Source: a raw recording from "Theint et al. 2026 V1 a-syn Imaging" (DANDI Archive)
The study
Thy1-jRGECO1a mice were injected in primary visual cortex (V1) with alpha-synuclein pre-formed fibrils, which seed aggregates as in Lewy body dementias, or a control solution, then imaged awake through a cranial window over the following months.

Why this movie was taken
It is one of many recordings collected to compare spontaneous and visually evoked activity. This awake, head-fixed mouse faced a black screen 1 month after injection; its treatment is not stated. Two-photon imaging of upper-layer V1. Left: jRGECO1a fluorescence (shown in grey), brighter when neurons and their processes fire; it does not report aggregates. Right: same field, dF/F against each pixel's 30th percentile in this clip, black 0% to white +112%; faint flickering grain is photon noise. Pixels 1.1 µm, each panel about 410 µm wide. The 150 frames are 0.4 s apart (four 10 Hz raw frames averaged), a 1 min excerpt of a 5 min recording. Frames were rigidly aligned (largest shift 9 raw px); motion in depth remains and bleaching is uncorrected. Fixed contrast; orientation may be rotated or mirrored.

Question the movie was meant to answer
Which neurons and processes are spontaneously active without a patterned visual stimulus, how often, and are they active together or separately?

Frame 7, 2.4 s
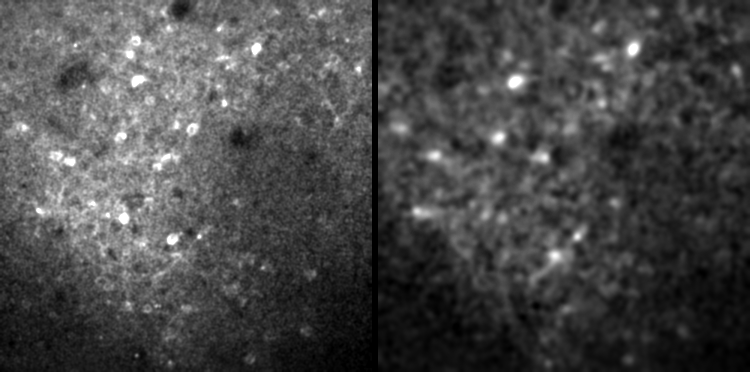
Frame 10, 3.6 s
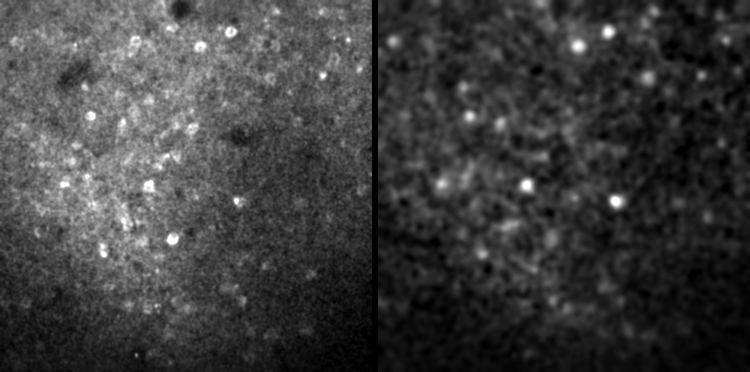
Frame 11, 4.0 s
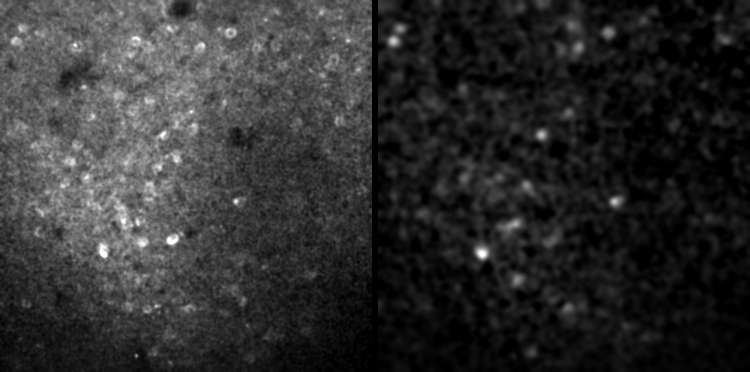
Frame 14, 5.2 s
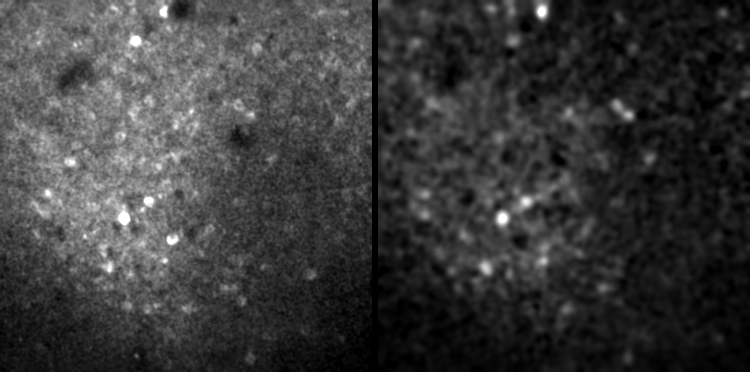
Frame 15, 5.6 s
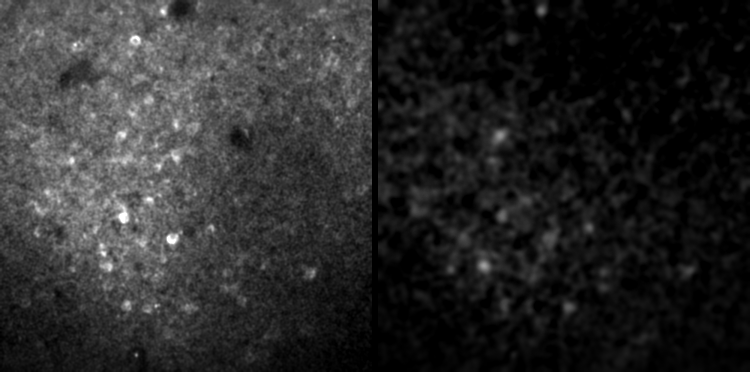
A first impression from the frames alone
The pattern seen at 1.6 s appears to return at 17.6-18.4 s. By eye across the contact sheets, the same places light up at 1.6 s and again 16 s later: the evenly spaced upper-left row of three, the near-top cell, the central-pair cell, the lower soma and the adjoining patch. They are weaker at 1.6 s, when neuropil is only slightly raised, and stronger in the large rise. The notes say largely different cells join each rise, so a returning set would be new. It could be a recurring spontaneous ensemble, with the weak version occurring without a strong shared wave. The main alternative is that the tissue reached the same depth twice and brought the same somata into focus. The lower pair cell was already in focus before 17.6 s, which argues against focus for that cell. The row spans about 50 µm, probably too far for lateral motion copies of one cell.

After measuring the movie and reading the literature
Same scattered bright spots return 16 s later
In one awake mouse facing a black screen, 12 of 25 bright sources in visual cortex, mostly nerve cell bodies, that were lit at 1.6 s were lit again at 17.6 s, more than chance allows; a returning group of active cells is the likeliest reason, but a matching shift in tissue depth was not excluded.

The test that would settle this, an independent measure of imaging depth, could not be run, and the substitutes do not all favour neurons firing. What is firm is the return itself.

At 1.6 s (frame 5) a set of scattered sources, mostly cell bodies, brightens within one 0.4 s frame: the upper-left row of three, a cell near the top, the lower soma and its adjoining patch, and several the reader did not list. At 17.6 s (frame 45) many of the same places brighten again. This is the best population match among 9,180 well-separated frame pairs. Of 25 active sources in each frame 12 are shared, where shuffles expect 3.4 and never exceed 7. Shuffling only within the active periods leaves an excess (12 vs 4.0, p = 0.001), as do onset counting corrected for all pairs (p = 0.007), merging neighbours and dropping clipped sources. At the strictest threshold it thins to 6 sources, p = 0.01. One listed member, the lower cell of the central pair, was already lit before frame 5.

Did the cells fire together, or did the tissue return to one depth? Against firing, pixels away from active sources also match between the two frames, the match does not weaken with distance from the sources, dark landmarks agree, and places that dim at frame 5 are dimmest of all other frames at 45. Such pixels also carry neuropil activity, and removing local background brightness shrinks the match to the 98th percentile. For firing, relative brightness differs between visits (ratios 0.32-2.73), some sources later climb while others vanish within two frames, and axes built from quiet frames separate frame 5 from 45. Frames 4 and 6 share the dimming yet most of the set is dark. I put returning co-activity at about 0.6 and a mainly depth-driven return at 0.3.

The cause is untested. Both visits fall in periods of raised activity, with field-wide rises of 12% and 20%, so a return without a shared wave is only partly supported. No movement record exists, so a repeated movement serves as well as an internal assembly.

None of five other clips shows a comparable return: one event in one mouse of undisclosed treatment. The source preprint could not be opened. Recurring spontaneous ensembles in awake mouse V1 are already published (PMC8376248), so at best this adds an instance, to be tested in the full 5 min recording with depth and behaviour measured.

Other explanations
1. The tissue came briefly to the same depth at 5 and 45: about 0.3 as main cause, not excluded. For: field-wide match of source-free pixels and dark landmarks, shared dips; an abrupt step in the quiet image at frame 44. Against: unequal brightness ratios, diverging later traces; opposite sides of quiet-frame axes; the match shrinks when local background is regressed out; somata reported to change relatively little with a few µm of axial shift (PMC7318612). A mixture of activity and depth is plausible.
2. Shared movement or arousal drive of a responsive subset. Cannot be separated from an ensemble: no behaviour record. A general active-period effect alone leaves the excess unexplained; the same movement made twice would explain it.
3. Chance: about 0.03 (corrected p = 0.007).
4. Lateral motion copies or repeated frames: under 0.02.
5. Neuropil in the masks: part of the patch (centre 0.36, ring 0.32 at frame 5), not the somata.
Processing: averaging four raw frames can blend motion and order events only to 0.4 s; alignment removes sideways shifts, not depth; the 30th-percentile baseline applies only to the right panel, and the tests used the left panel. None of these creates distant matching sources by itself, but uncorrected depth motion in the raw data could. The 1 min excerpt decides which returns can be seen at all.

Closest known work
PMC8376248 (opened, passages) is nearest: two-photon imaging of layer 2/3 visual cortex in awake mice, spontaneous activity before a static blue screen; groups of co-active cells recur within 5 min sessions and over weeks, beyond shuffles. Same: a set of V1 cells returning without patterned stimulus. Differs: GCaMP6, multiplane, many returns. Left as new: only one further instance, with jRGECO1a.
PMC8643497 (opened, passages): alpha-synuclein-seeded mice, awake S1; whisking-related pairwise correlation raised, stationary unchanged. Same: co-activity in a synuclein model. Differs: area and seeding site; no returning sets in the passages read.
PMC7318612 (opened, passages): axial motion falsifies synaptic signals in awake V1, somata relatively less. Bears on the depth rival.

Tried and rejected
- Whole source-free correlation as a depth gauge: the best matches are nearly all bright frames, so neuropil enters it; the distance test was meant to separate the two and came out against a local-activity account, without telling depth from field-wide neuropil.
- Frame-to-frame dips of silent cells: few at any step, including the known step at frame 44, so the measure could not detect a plane change.
- Bright silent landmarks: 5-45 at the 94th percentile, lower than 5-42 and 5-30; only 86 of them.
- Replay in the same order: matched pairs 5-45, 7-39, 15-43 are out of order.
- Circular shifts: too lenient (mean 0.2), not relied upon.
- Full 5 min, 10 Hz frames, depth stack and behaviour: not available.

